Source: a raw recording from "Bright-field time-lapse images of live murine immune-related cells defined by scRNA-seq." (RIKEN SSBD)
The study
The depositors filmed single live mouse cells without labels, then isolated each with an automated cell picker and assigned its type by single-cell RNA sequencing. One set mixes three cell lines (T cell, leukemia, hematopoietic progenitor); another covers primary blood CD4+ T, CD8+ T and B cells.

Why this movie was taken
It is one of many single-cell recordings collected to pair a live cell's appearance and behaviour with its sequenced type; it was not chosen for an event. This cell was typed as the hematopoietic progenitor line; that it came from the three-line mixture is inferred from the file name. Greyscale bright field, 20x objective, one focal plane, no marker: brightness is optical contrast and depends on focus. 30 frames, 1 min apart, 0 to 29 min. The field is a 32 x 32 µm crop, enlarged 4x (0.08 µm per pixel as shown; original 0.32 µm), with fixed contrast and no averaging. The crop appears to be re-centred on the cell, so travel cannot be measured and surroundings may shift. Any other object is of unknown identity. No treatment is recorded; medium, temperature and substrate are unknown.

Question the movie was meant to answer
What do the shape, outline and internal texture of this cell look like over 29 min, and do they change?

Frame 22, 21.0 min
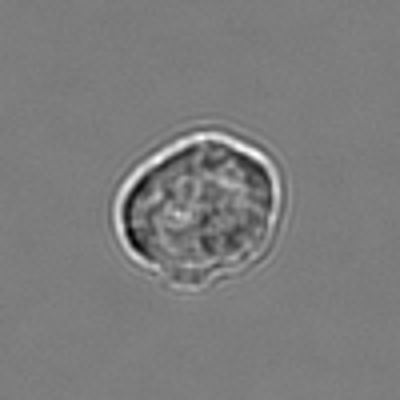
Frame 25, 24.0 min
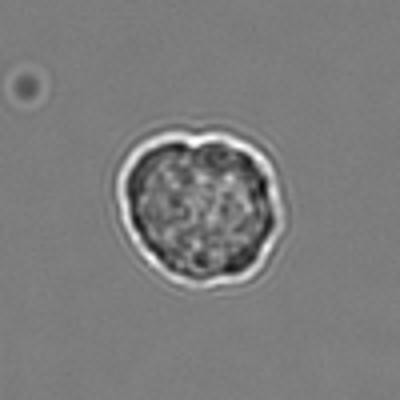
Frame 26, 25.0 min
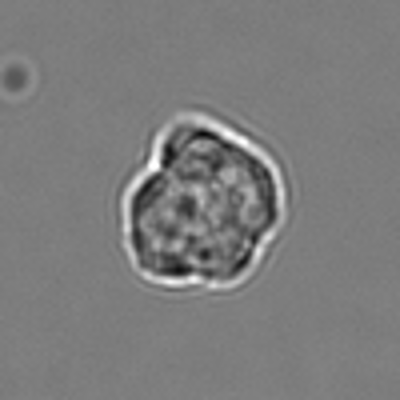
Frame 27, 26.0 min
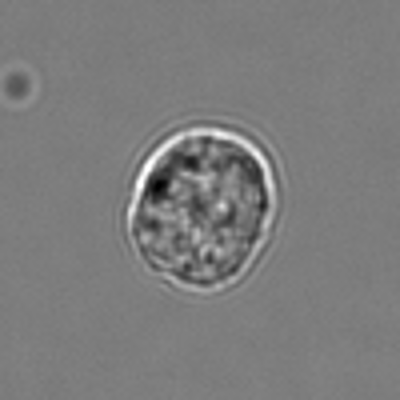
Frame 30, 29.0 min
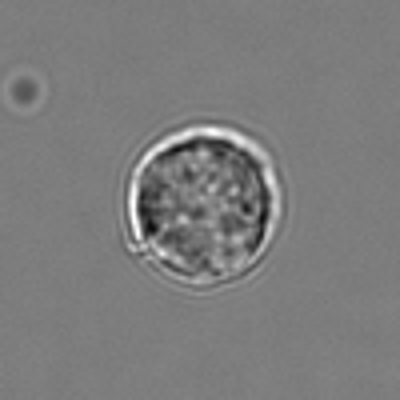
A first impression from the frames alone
A surface weak spot may travel about halfway round the cell, like a circulating bleb. Seen: the most disturbed stretch of the outline shifts in one rotational sense. It is a thin stepped edge at upper right (22 min), a pale pocket near the top (23), a notch at the top (24), a shoulder with a deep notch at upper left (25), a dense spot inside the upper-left edge (26), a flattened left flank with a dark patch inside (27), and a nick with a bead at lower left (28). That is roughly half a turn in 6 min. Other marks hardly moved from 24 to 25 min (the right-hand corner and a dark spot), so rigid rotation does not easily explain that step. Established: in some embryonic and other blebbing cells, a bleb can travel round the periphery as cortex re-forms on one side and detaches on the other (circus movements). Inference: the separate folds and bulges in the notes could be one travelling cortical instability. Against it: the features differ in form, other dents are present, and the nick moves slightly the other way from 28 to 29 min.

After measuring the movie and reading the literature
Apparent circling surface dent likely is separate dents
In one live mouse blood-progenitor cell a disturbed patch of surface seems to shift up to a quarter turn over three minutes, but the rest of its supposed half-circle journey is made of other, separate irregularities, so a single travelling weak spot is not shown.

The claim: one weak place in the surface of a rounded mouse hematopoietic progenitor cell travels about half way round in the last six to seven minutes, like a circulating bleb. Two tests it needs cannot be passed here. Following one bleb needs second-scale frames, and whole-cell turning cannot be subtracted because interior texture loses its identity within a minute. A third, whether the two halves of the track belong together, came out against it.

What is seen, in one cell and 4 of the 8 frames: a pale stepped edge near 48 deg in frame 23, a pale patch near 70, a notch at 96, and a deeper notch at 141 in frame 26. Outline disturbance is ordered beyond chance there (scanned p=0.007), and the choice of cell centre does not create it. But the path behind that number covers only 42 deg, a nearly stationary mark fits moderately (p=0.015), and the notch-only, quarter-turn version is not significant (p=0.30).

The rest fails. In frame 27 the rim where the site should be is smooth. A broad pale sector has appeared over the lower edge and its core stays at about 273-327 deg to the end, while the late nick moves back from about 240 to 213 deg. Rotating frames 27-30 arbitrarily against frames 23-26 gives an equally good path in 15-47% of cases. Several dents coexist in frames 26 and 28.

Evidence the other way: eight-frame scores are nominally significant for three signals (p 0.01-0.02), frame-order shuffles give 0.011-0.056, and bulges advance in the claimed sense in frames 27-30 (p=0.006), though notches run opposite (p=0.019). The same path test flags 2 of 5 other movies; in the progenitor movie plate1_95 the frames show smooth rings and separate bumps, not a travelling site. No clear travelling site was seen in 0 of 5.

Imaging: the record describes one focal plane, enlarged fourfold without averaging. One-minute sampling could join different events into a track, and one plane could make pale rim sectors or hide rolling. Both remain open.

The likely biology is ordinary: transient bulges and dents. Blebs in Arp3-depleted T cells last about 51 s (PMC7028084), less than a frame interval, but that these marks are blebs, and any cortical cause, is untested. The record reports nothing on this and no paper was found. 'Not real' refers to the half-turn journey; the dents are real.

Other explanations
1) One local shift of a fold or weak spot by 42-90 deg in frames 23-26, then a separate pale sector below (about 22%). For: scanned p=0.007-0.022; order robust to the choice of centre. Against: notch-only p=0.30; near-stationary fit p=0.015; form changes from pale step to inward notch; four frames, one cell.
2) Half-turn circus movement, as proposed (about 5%). For: nominal 8-frame p 0.01-0.02, shuffles 0.011-0.056, bulges CCW in f27-30. Against: unsupported link, smooth rim in f27, nick reverses, notches run clockwise.
3) Cell rotation or rolling (about 6%). Interior correlation peaks of 0.29-0.45 in frames 23-30 overlap the unrelated and far-apart nulls (0.28-0.47), while a synthetic 30-deg turn with added noise is recovered at 0.70 or more. In-plane turning with preserved texture is excluded; rolling, or turning with changing texture, is not.
4) Focus (about 2% alone): pale rim sectors may be edge out of the single focal plane; likely contributes to the f27-30 sector, untested.

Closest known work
Nearest opened: PMC7028084 (passages): blebs in Arp3-knockdown cytotoxic T cells, expansion 19 s, retraction 32 s, about 3 um. Same: blood-lineage cells with short-lived surface bulges. Differs: knockdown cells, blebs at the leading edge, no circulation in the matched passages. Left as possibly new: only an unlabelled 42-90 deg shift over four frames in one progenitor-line cell.
PMC4328143 (passages): blebbing of unpolarised zebrafish progenitors modelled as random fluctuations of cortical contractility. Same: random-site view. Differs: embryonic fish cells, myosin-labelled.
PMC9337749 (bleb review; searched for circus/rotat/circumferen/circular, no match).
PMC4632591 (model; passages): axisymmetric bleb retraction, no lateral travel in the matches.
PMC2064349: not in the open collection.
Circus movements are recalled as established knowledge; checks returned no open paper shown to report them.

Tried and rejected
Interior texture correlation to subtract rotation: control works, real texture decorrelates within 1 min. Rim-dimness and inner-dark paths: no order at p<0.05 in the four windows tried. Lag-1 angular correlation in frames 23-30: not above null. Flexible monotone path over eight frames: nominally significant but follows features other than the reader's chain, and also flags 2 of 5 other movies. Centre choice as an artefact: rejected for frames 23-26 and the nick reversal. Duplicated frames or background drift: none. P values are not corrected for the several signals and window lengths.

